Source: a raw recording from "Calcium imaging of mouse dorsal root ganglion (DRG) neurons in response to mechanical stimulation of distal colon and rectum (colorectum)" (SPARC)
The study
The authors stimulate the distal colon and rectum (colorectum) mechanically and chemically, and image DRG neurons to characterise colorectal sensory neurons and where they lie.

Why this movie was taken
It is one of many recordings across ganglia and mice, not chosen for what it shows. It films the L1 DRG of a male mouse (25.8 weeks, saline group), live ex vivo and still connected to the colorectum. VGLUT2 sensory neurons express GCaMP6f (brighter when calcium rises). The file name suggests graded distension, in steps from 15 to 60 mmHg; onset times are not recorded. Only a small share of the neurons serve the colon. Top: widefield fluorescence, reduced in size. Bottom: same field, aligned, each spot's rise over its baseline relative to its surroundings (black none, white 4%), lightly smoothed in space and time. Changes shared by the whole field are hidden there; focus shifts, movement or drifting debris can light it up, and rings or crescents when tissue shifts are probably dust. 175 frames, one in 12 of 2100, cover about 35 s (timing from this mouse's other recordings); brief events can be missed. Scale unknown.

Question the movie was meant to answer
Do any neurons in this ganglion change their calcium signal during the recording, and if so where and when?

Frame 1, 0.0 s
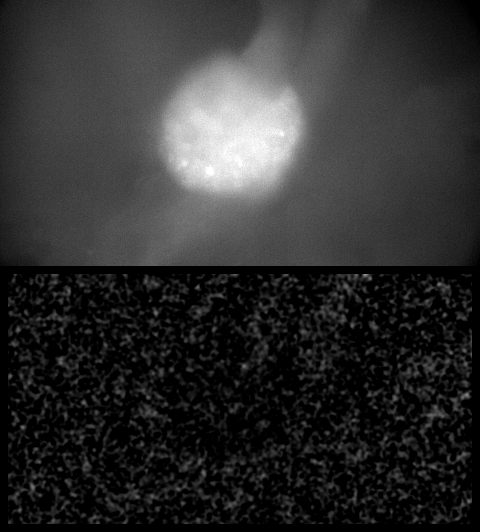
The L1 dorsal root ganglion houses the cell bodies of sensory neurons, each sending one axon branch to the periphery and another to the spinal cord. Here the ganglion forms a compact, rounded mass of GCaMP6f-expressing neurons, continuous with paler bundles of axons at both ends; the frame alone does not tell me which is the dorsal root and which the peripheral nerve. From other work, colorectal afferents with somata in the T10-L1 ganglia reach the gut through the lumbar splanchnic nerves (PMC6288476). Stretch of the gut wall opens mechanically gated channels in their endings, spikes travel to the ganglion and invade the soma, and calcium enters through voltage-gated channels, brightening GCaMP6f for a fraction of a second or more. The experiment asks which few neurons, among many serving skin, muscle and other viscera, respond to what is probably graded colorectal distension.

At the start the ganglion looks quiet. Most somata blur into a shared glow, and a few stand out near the margins, especially at the end away from the paired bundles. Their steady brightness could reflect high GCaMP6f expression, raised resting calcium, autofluorescence or simply better focus, so it is not evidence of firing. The relative-change map shows fine noise, weaker over the ganglion than outside it, and a faint haze over the outer bundle and distant tissue where no cell bodies lie. No soma-sized spot marks a neuron above its baseline.

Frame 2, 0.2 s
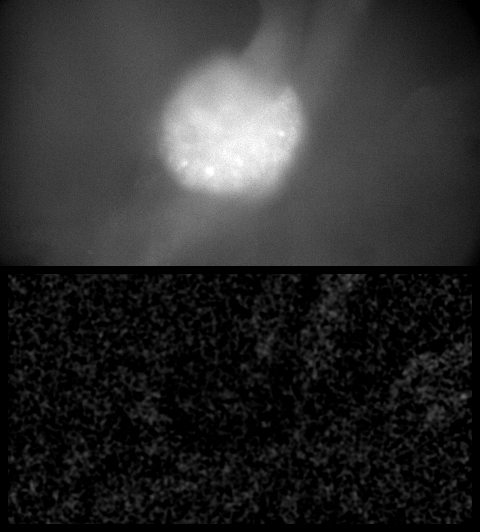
The ganglion's neurons stay quiet over this fifth of a second. The same few bright somata near the margin hold their brightness, and no soma-sized spot rises above its surroundings in the relative-change map. GCaMP6f brightens within tens to a few hundred milliseconds of a spike burst in other neurons, so a strong volley reaching a well-focused soma should already have begun to show; weak firing or cells deep in the blur could still be missed.

The only structure in the map is a faint, broad haze along the outer of the paired bundles and over tissue well away from the ganglion. It is too diffuse to be a cell body, and probably reflects slight movement or uneven background light rather than calcium entering axons. The map's finer speckle has weakened everywhere, inside and outside the ganglion, which fits the time-smoothing and not a change in the neurons.

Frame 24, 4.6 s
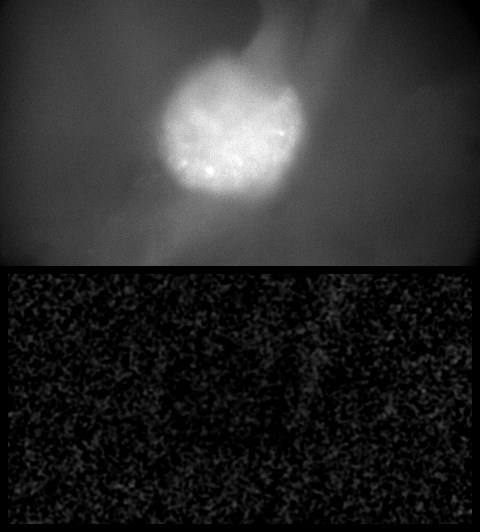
The ganglion's neurons remain quiet through the first 4.6 s. No soma-sized spot over the ganglion rises above the speckle and persists from sample to sample, and the tissue holds almost still until about 4.4 s, so this is probably the unstimulated baseline. Silence is what would be expected of colorectal afferents whose endings have not yet been stretched, although weak or deep firing could be missed.

At 4.6 s the tissue begins to change. The outer axon bundle dims by nearly 3% within a fifth of a second, the ganglion by about 1%, and the haze over the bundle and the distant tissue starts to weaken with them. Axons firing would not explain a matching fade in separate tissue, so this is better read as movement or a focus change. A stimulus starting to tug on the attached nerves is the likely cause, because this ganglion also shifts at 4.4-4.6 s in another distension recording and in two recordings of flow along the gut lining. No pressure record confirms it.

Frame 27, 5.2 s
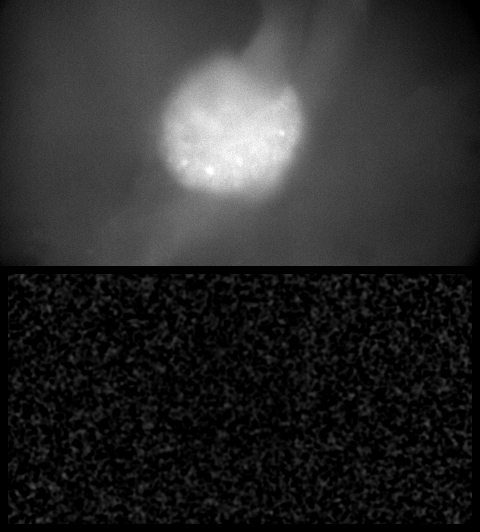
The ganglion and its nerves are displaced abruptly, probably as the first distension step pulls on the attached gut. The dimming that began by 4.6 s levels off by 5.0 s, leaving the outer axon bundle 6-7% dimmer than before, the surrounding tissue about 3% and the ganglion about 2%. Such a sudden change with a plateau does not look like bleaching, and the very unequal losses between regions do not fit a change of lamp brightness alone. In published work on a similar mouse preparation the colorectum was distended in 5-second steps of 15, 30, 45 and 60 mmHg (PMC6513768), so this may be the 15 mmHg step.

No neuron shows a detectable calcium rise with the shift. A strong, low-threshold stretch afferent in good focus should already have begun to brighten; weak or deep responses could be missed. The last of the haze along the outer bundle is gone by about 5.0 s, leaving even speckle inside and outside the ganglion. It disappeared with the displacement, which confirms that it marked where the tissue lay and not calcium in axons.

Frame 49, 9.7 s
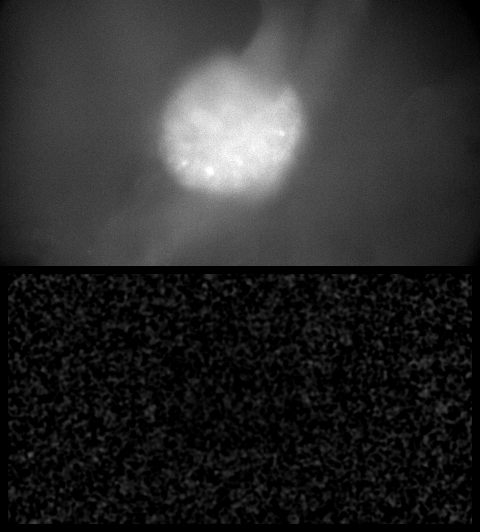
The ganglion's neurons stay at their calcium baseline through 9.7 s. No soma-sized spot in the relative-change map persists between sampled frames, and the speckle is no stronger over the ganglion than over the surrounding tissue. A sustained discharge in a well-focused cell should have shown, so if the gut is being held at a first, mild pressure, it drives no strong firing among the well-focused neurons. Brief, weak or deep responses remain possible. That would fit the small share of L1 neurons serving the colon.

The ganglion keeps its displaced position, with steady dimming, until about 9.3 s. Then the surrounding tissue brightens by nearly 1% and the bundle and ganglion slightly less by 9.7 s. This small return comes about 5 s after the shift began, as expected if a 5-second distension step is ending. It recovers only a small part of the change, so the tissue seems to have settled into a new position.

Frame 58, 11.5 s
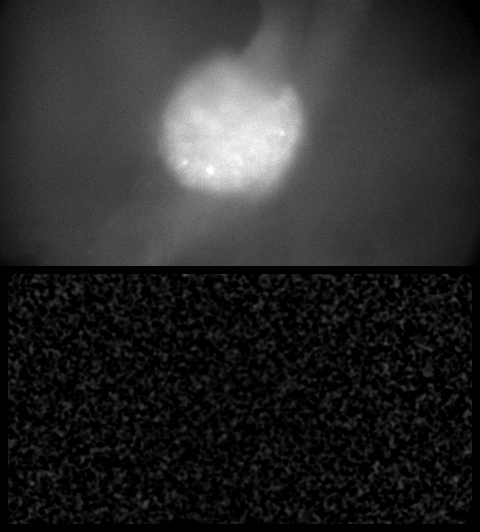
The ganglion's neurons remain at their calcium baseline through 11.5 s, although a second stimulus step has probably begun. After brightening slowly to about 10.9 s, the whole field dims again, the outer bundle by about 2% and the ganglion by 1% by 11.5 s. Another distension recording of this ganglion dims at the same moment, while its flow recordings do not, which favours a pressure step. In the published sequence the second step is 30 mmHg, already in the range considered noxious for the mouse colon (PMC6513768).

No soma-sized spot brightens and persists across the closely spaced samples. The speckle is weaker over the ganglion than over the dimmer tissue around it, as expected where more light reduces the relative noise. A lasting local rise of about a percent in a well-focused soma should therefore be visible, which makes this silence informative for superficial cells. Deep neurons remain harder to judge, because the glow of overlying and neighbouring cells dilutes their signal.

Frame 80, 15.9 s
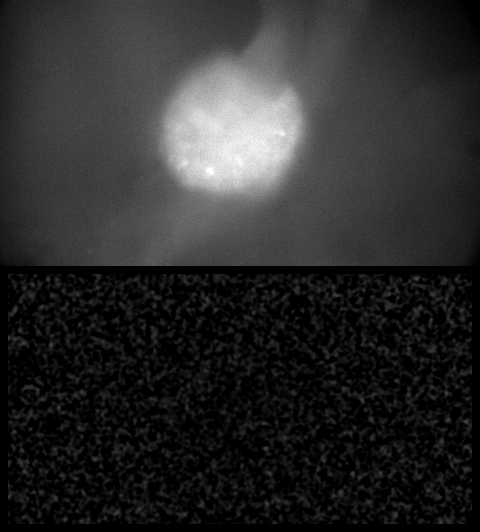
The ganglion's neurons stay at baseline through 15.9 s, so nearly half the recording has passed without a detectable calcium response in any soma. The field stays dim until about 15.7 s and then starts to brighten, close to 5 s after it dimmed near 10.9 s. This probably marks the end of a second distension step. If so, two pressure steps have passed without strong firing in any well-focused neuron.

The silence also argues against frequent strong spontaneous bursting in these cells. A high threshold is one possible explanation. In other work, serosal and mesenteric colonic afferents respond mainly to noxious distension, above about 40 mmHg, and the mesenteric class occurs only in the splanchnic pathway that serves L1 (PMC6288476). The pressure at this moment is not recorded, and neurons serving skin, muscle or other organs would stay silent at any gut pressure. The few brighter specks in the map do not hold a place from sample to sample, so they give no evidence of firing.

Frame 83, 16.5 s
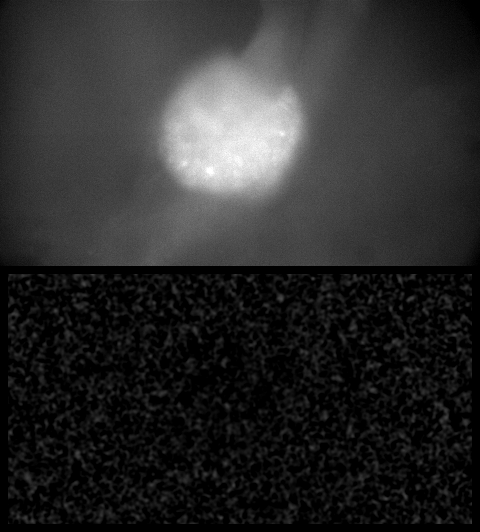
The ganglion settles back toward its earlier position, probably as the gut is released between two pressure steps. The brightening that began near 15.7 s is complete by about 16.1 s and then holds, and the neurons stay at their calcium baseline. No soma-sized spot over the ganglion rises and persists in the relative-change map. The absence of any rise on release argues against a strong off-response in a well-focused cell, though 0.6 s is short and weak or deep firing could be missed.

From 16.1 s the map's only hint of persistence is a faint, ill-defined patch in the tissue well away from the ganglion, on the side of the paired bundles. It barely exceeds the speckle and lies where no DRG cell bodies are visible, so it is more likely background movement or drifting debris than a neuron responding.

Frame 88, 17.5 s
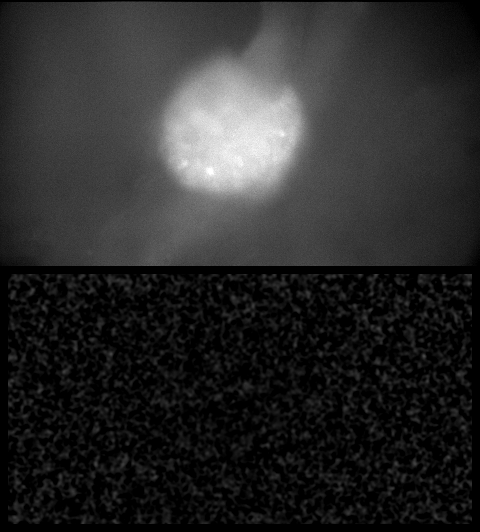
The ganglion is pulled again, and one deeper neuron may be starting to raise its calcium. Between 17.3 and 17.5 s the outer axon bundle dims by about 3.5% and the ganglion by nearly 2%, and the alignment has to move the whole image, leaving an empty strip along its edge. Another distension recording of this ganglion shifts at the same moment and its flow recordings do not, so this is probably a third pressure step, 45 mmHg if the published sequence applies (PMC6513768).

As the tissue shifts, a faint, soma-sized patch appears in the ganglion's interior, toward the paired bundles, about half a percent above its surroundings. A colorectal afferent recruited by stronger stretch could look like this. The movement itself could also light up such a spot, so one sample is not enough to call it firing. The well-focused marginal neurons show no rise that stands out, and the faint patch noted outside the ganglion is lost in the speckle.

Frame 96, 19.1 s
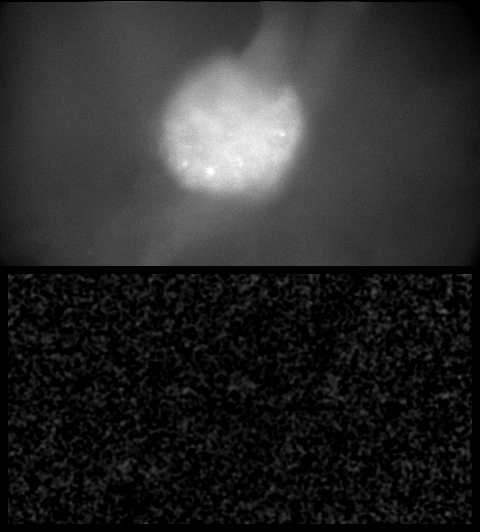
One deeper neuron probably raises its calcium through this interval. The soma-sized patch in the ganglion's interior, toward the paired bundles, recurs at the same place in every sample, about half to three-quarters of a percent above baseline. It is clearest around 17.7 and 18.3 to 18.5 s and fainter, but not gone, at 19.1 s. Its soft edges and the lack of a distinct soma in the fluorescence image fit a cell out of focus, beneath scattering tissue.

The rise began as the tissue shifted, so movement must be considered. The ganglion was also displaced during the previous step, from about 11 to 15.7 s, and this place did not brighten then, which favours calcium. A faint crescent elsewhere in the ganglion does appear with the shift and is probably dust, but the patch is rounded and has no matching dark side. If the gut is now held at a higher pressure, a high-threshold afferent is one candidate; spontaneous firing or another input is equally possible.

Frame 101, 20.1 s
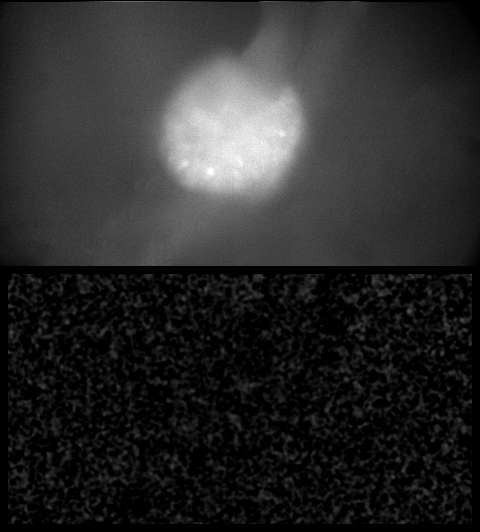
The deeper neuron probably holds its calcium slightly raised. Its patch is hard to tell from speckle in any single sample between 19.3 and 19.9 s, but together these samples stay about 0.4 to 0.5% above baseline at the same place, with a slightly clearer hint at 20.1 s. Noise would wander or average away, so persistence at one spot for nearly three seconds favours a weak, continuing discharge. In comparable DRG recordings, GCaMP6f follows single spikes at up to 4 Hz (PMC6513768), so one short burst would have cleared by now.

The tissue stays in its displaced position throughout, as expected if the gut is still being held at one pressure. Slight movement therefore cannot be dismissed as a contributor, since the rise and the displacement began together. The well-focused marginal neurons show no rise that stands out in the map.

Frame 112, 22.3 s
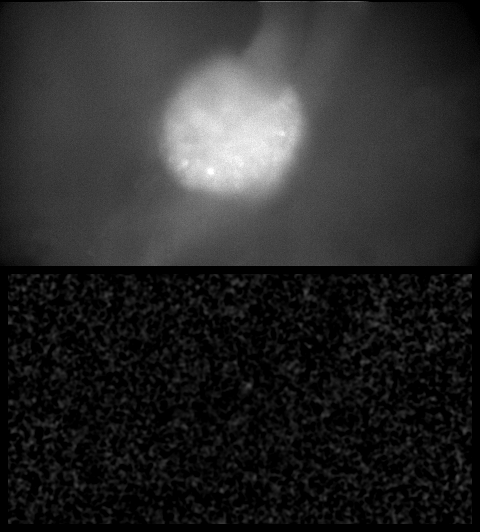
The deeper neuron probably keeps its calcium raised through 22.3 s. The patch toward the paired bundles brightens and weakens but does not return to baseline, staying between about 0.4 and 0.75% and standing out most clearly at 20.3, 21.1 and 22.3 s. The spot at 22.3 s is therefore the same signal and not a fresh event. Over the nearly five seconds since 17.5 s, no other place in the ganglion shows as strong a change relative to the previous displaced period, between about 11 and 15.5 s. Repeated low-rate spiking in a buried soma would give such an uneven, sustained rise.

The tissue remains displaced until 22.3 s, which fits a distension step lasting close to 5 s. A slowly adapting stretch afferent would keep firing during such a step. The coincidence is suggestive only: the pressure is not recorded, and a displacement that began with the signal could still contribute. No distinct cell body brightens in the fluorescence image, and the well-focused marginal neurons show no comparable rise.

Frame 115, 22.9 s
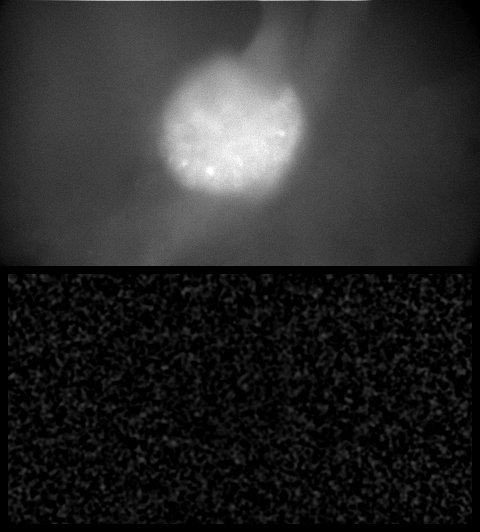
The deeper neuron's calcium begins to fall as the tissue is released. Its spot is still visible at 22.5 s, then weakens to roughly a third of a percent by 22.9 s, about half its level at 22.3 s. At the same time the outer axon bundle brightens by about 3% between 22.3 and 22.5 s and the ganglion by more than 1%, and the empty strip along the image edge closes. This is the return expected at the end of a distension step, some 5 s after it began.

A stretch-driven afferent should stop firing when the gut wall relaxes, and its calcium should then clear within a second or so, so the timing fits. It also fits a spot partly lit by the displacement. The tissue jumps back within one sample while the spot fades over several, and although the map's time-smoothing blurs such edges, the slower fall leans toward calcium being cleared. The well-focused marginal somata show no matching change.

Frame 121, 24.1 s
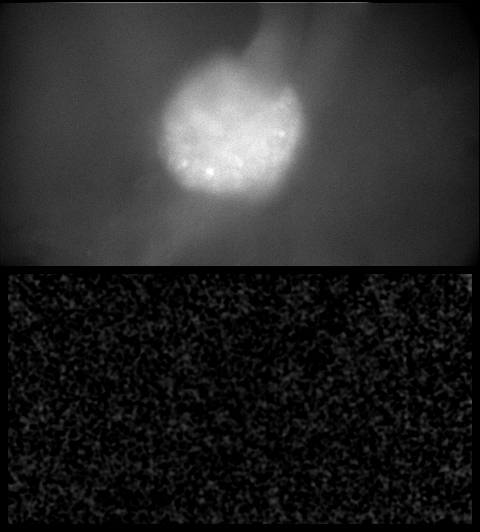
The deeper neuron returns to its calcium baseline, and a further pull on the tissue follows. Its patch falls from about a third of a percent at 22.9 s to the speckle by 23.5 s, while the ganglion stays still in its released position. Because nothing moves during this last part of the fall, clearance of calcium after the spiking stopped explains it better than displacement does.

Between 23.9 and 24.1 s the outer axon bundle dims by about 4.5% and the ganglion by about 2%, and the alignment has to move the image further than before. This is the same kind of shift as at 17.4 s but larger, as expected of a stronger distension, 60 mmHg if the published order applies (PMC6513768). Another distension recording of this ganglion shifts at the same moment. The faint unevenness beside the outer bundle and in distant tissue appears with this displacement and is not calcium entering axons. No neuron has yet responded to the new step.

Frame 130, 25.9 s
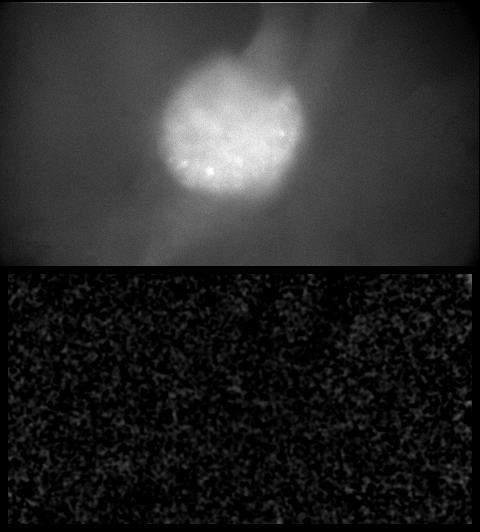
The ganglion's neurons show no calcium response through 25.9 s, although the tissue is held in its most displaced position so far. The deeper neuron that was raised from about 17.5 to 22.9 s stays at or slightly below baseline. The ganglion was displaced then too, so displacement alone does not light that spot, and its earlier rise is now better explained by calcium. Its silence also argues against a neuron that simply fires more as the gut is stretched harder, unless it fatigued or this step differs from what I assume.

A faint patch over the interior from 25.3 to 25.9 s is a short arc a little to one side of that neuron's place. Another arc lies elsewhere in the ganglion, and it had appeared with the previous displacement and vanished on release. Shapes that switch with the tissue's position are probably dust, not cells. The unevenness beyond the outer axon bundle, with its darker strip, persists as the displacement does, which supports movement over axonal calcium.

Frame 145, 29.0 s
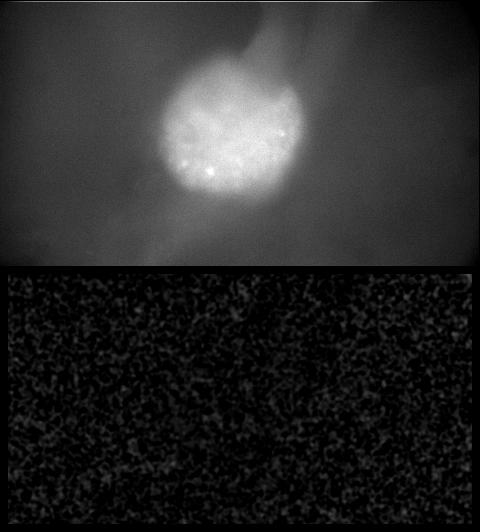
A neuron in the interior, just inward of the brightest marginal soma, probably begins to raise its calcium near 26.3 s. A soma-sized spot there climbs to about 0.6% above baseline by 26.8 s, holds near half a percent until 28 s, dips by 28.6 s and is rising again at 29.0 s. The tissue does not move while it climbs, so displacement is an unlikely cause, and this is the place that brightened most in the ganglion relative to the preceding two seconds. The rise starts more than two seconds into what is probably the strongest distension step. A slowly recruited or high-threshold afferent could behave this way, but so could a cell firing for unrelated reasons.

The deeper neuron toward the paired bundles stays at baseline until about 28.6 s, when a faint trace returns at its place. The arcs elsewhere in the ganglion and the unevenness along the outer bundle persist until about 28.6 s. By 29.0 s the bundle is brightening again, the expected start of release about 5 s after the shift.

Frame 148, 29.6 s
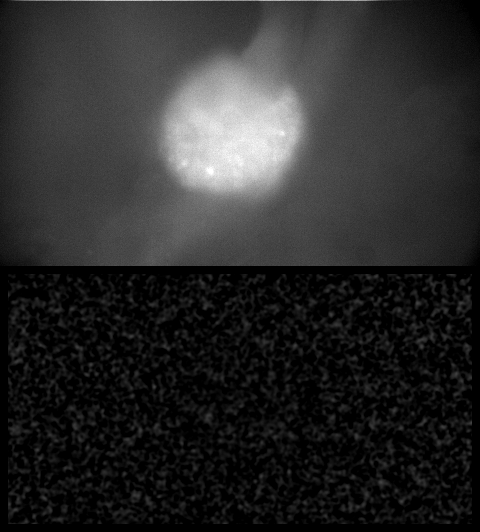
The neuron just inward of the brightest marginal soma keeps its calcium raised as the tissue is released. Its spot stays about 0.6 to 0.7% above baseline at the same place from 29.2 to 29.6 s, although the outer axon bundle brightens by about 3% between 29.0 and 29.2 s and the ganglion settles back. A signal that began while the tissue was held still, and survives the release, is more likely calcium than displacement. A stretch afferent would be expected to fall silent within a second or so of the gut relaxing, so the next few seconds will test that link.

The deeper neuron toward the paired bundles shows only a weak trace, clearest at 29.0 to 29.2 s and hard to separate from the speckle at 29.4 to 29.6 s. The arcs and the unevenness along the outer bundle disappear with the release, as expected of dust and movement and not of calcium in axons.

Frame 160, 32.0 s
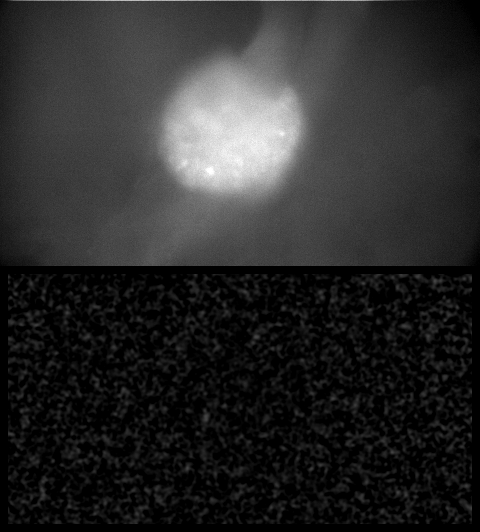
Two neurons in the ganglion's interior raise their calcium together, the clearest activity so far. The spot just inward of the brightest marginal soma strengthens from its level at 29.6 s, peaks at a little over 1% near 30.8 s, then eases but is still about 0.7% above baseline at 32.0 s. A second spot, deeper in and toward the paired bundles, climbs from about 30 s to nearly 1% near 31.2 s and falls to about a third of a percent by 32.0 s. It lies where the deeper neuron was active from 17.5 to 22.9 s, so it is probably the same cell.

The tissue holds still throughout, and neither spot was lit in the earlier released period near 23 to 24 s, so movement is an unlikely cause. A rise over about a second with a slower fall fits bursts of spikes admitting calcium that is then cleared. If the fourth distension step ended near 29 s, both peaks come about two seconds after release. Gut contraction after the stimulus, another input or spontaneous firing could explain that better than stretch itself.

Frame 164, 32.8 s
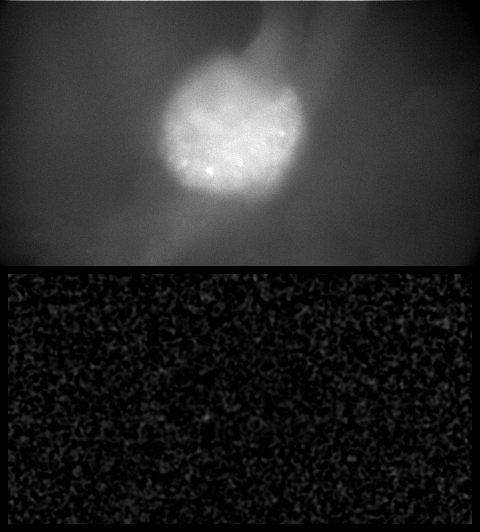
The neuron just inward of the brightest marginal soma keeps its calcium raised, at about 0.7 to 0.8% above baseline in every sample from 32.0 to 32.8 s. It has now been above baseline for about six seconds. A single short burst would have cleared long before, since GCaMP6f follows single spikes at up to 4 Hz in comparable DRG recordings (PMC6513768), so continued low-rate spiking is the likelier cause. The spot is compact, about as sharp as the marginal somata, which suggests a cell not far below the focal plane, dim at rest because it expresses little GCaMP6f or holds little calcium.

The deeper neuron does not visibly brighten again and sinks to about 0.2%. The two cells therefore behave separately after their shared peak, and a movement common to the whole ganglion would not do that. The gut has probably been released for more than three seconds, so this activity is not simple coding of the pressure, although after-discharge of a stretch afferent remains possible.

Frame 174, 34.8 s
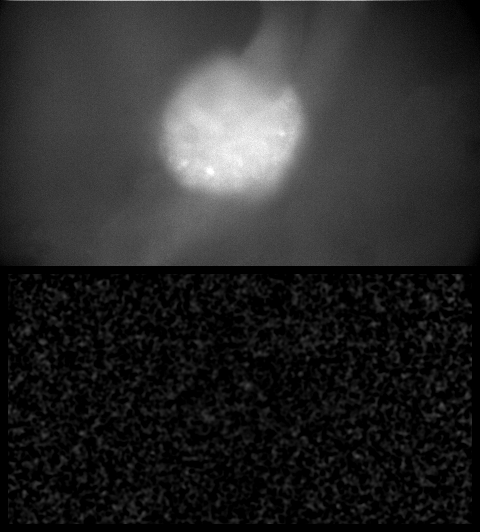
Both interior neurons remain active near the end of the recording. The one just inward of the brightest marginal soma stays at about 0.7 to 0.9% above baseline, clearest near 33.0 and 34.0 s, then declines to about 0.6% by 34.8 s, when its spot looks more spread and dim. It has been raised for about eight seconds, far longer than the calcium from one short burst should last, so repeated spiking is likely. The deeper neuron toward the paired bundles flickers weakly near 33.0 s, brightens again from about 33.8 s and reaches roughly 0.7% at 34.8 s, when it is the clearer of the two.

The tissue does not move in this interval, and the two signals follow different courses, one declining as the other climbs. That fits two separate cells firing independently and not a focus change shared across the ganglion. The activity outlasts the last probable pressure step by more than five seconds. A lingering response to distension, contraction of the gut or spontaneous firing could each produce it.

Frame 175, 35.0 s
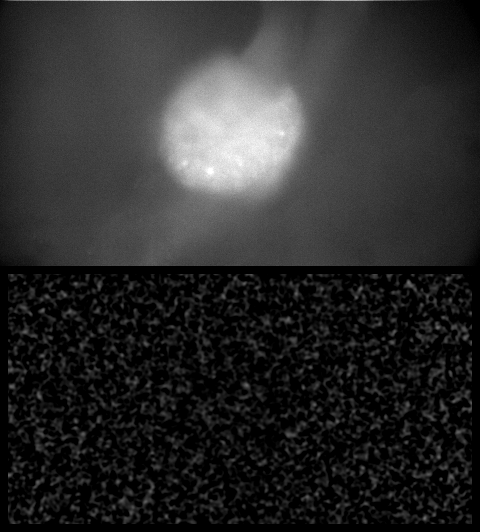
The deeper neuron, toward the paired bundles, probably ends the recording with its calcium still raised; its spot remains at the same place at 35.0 s. The neuron just inward of the brightest marginal soma can no longer be told from the speckle by eye, but its place is still about half a percent above baseline, so its calcium has probably not fully cleared. The speckle has strengthened everywhere, as expected where time-smoothing has fewer samples to average, so this last sample alone proves little.

Overall, one interior neuron was probably active from about 26.3 s to the end, and a deeper one from about 17.5 to 22.9 s and again from about 29 s. Both rises are about a percent or less for most of their course, below the 3% within 200 ms used to detect responses in related work (PMC6513768). The tissue shifted in four steps of about 5 s, probably the distension sequence. The deeper cell was active during the third but not the stronger fourth, and both outlasted the last release, so neither tracks stretch in a simple way.

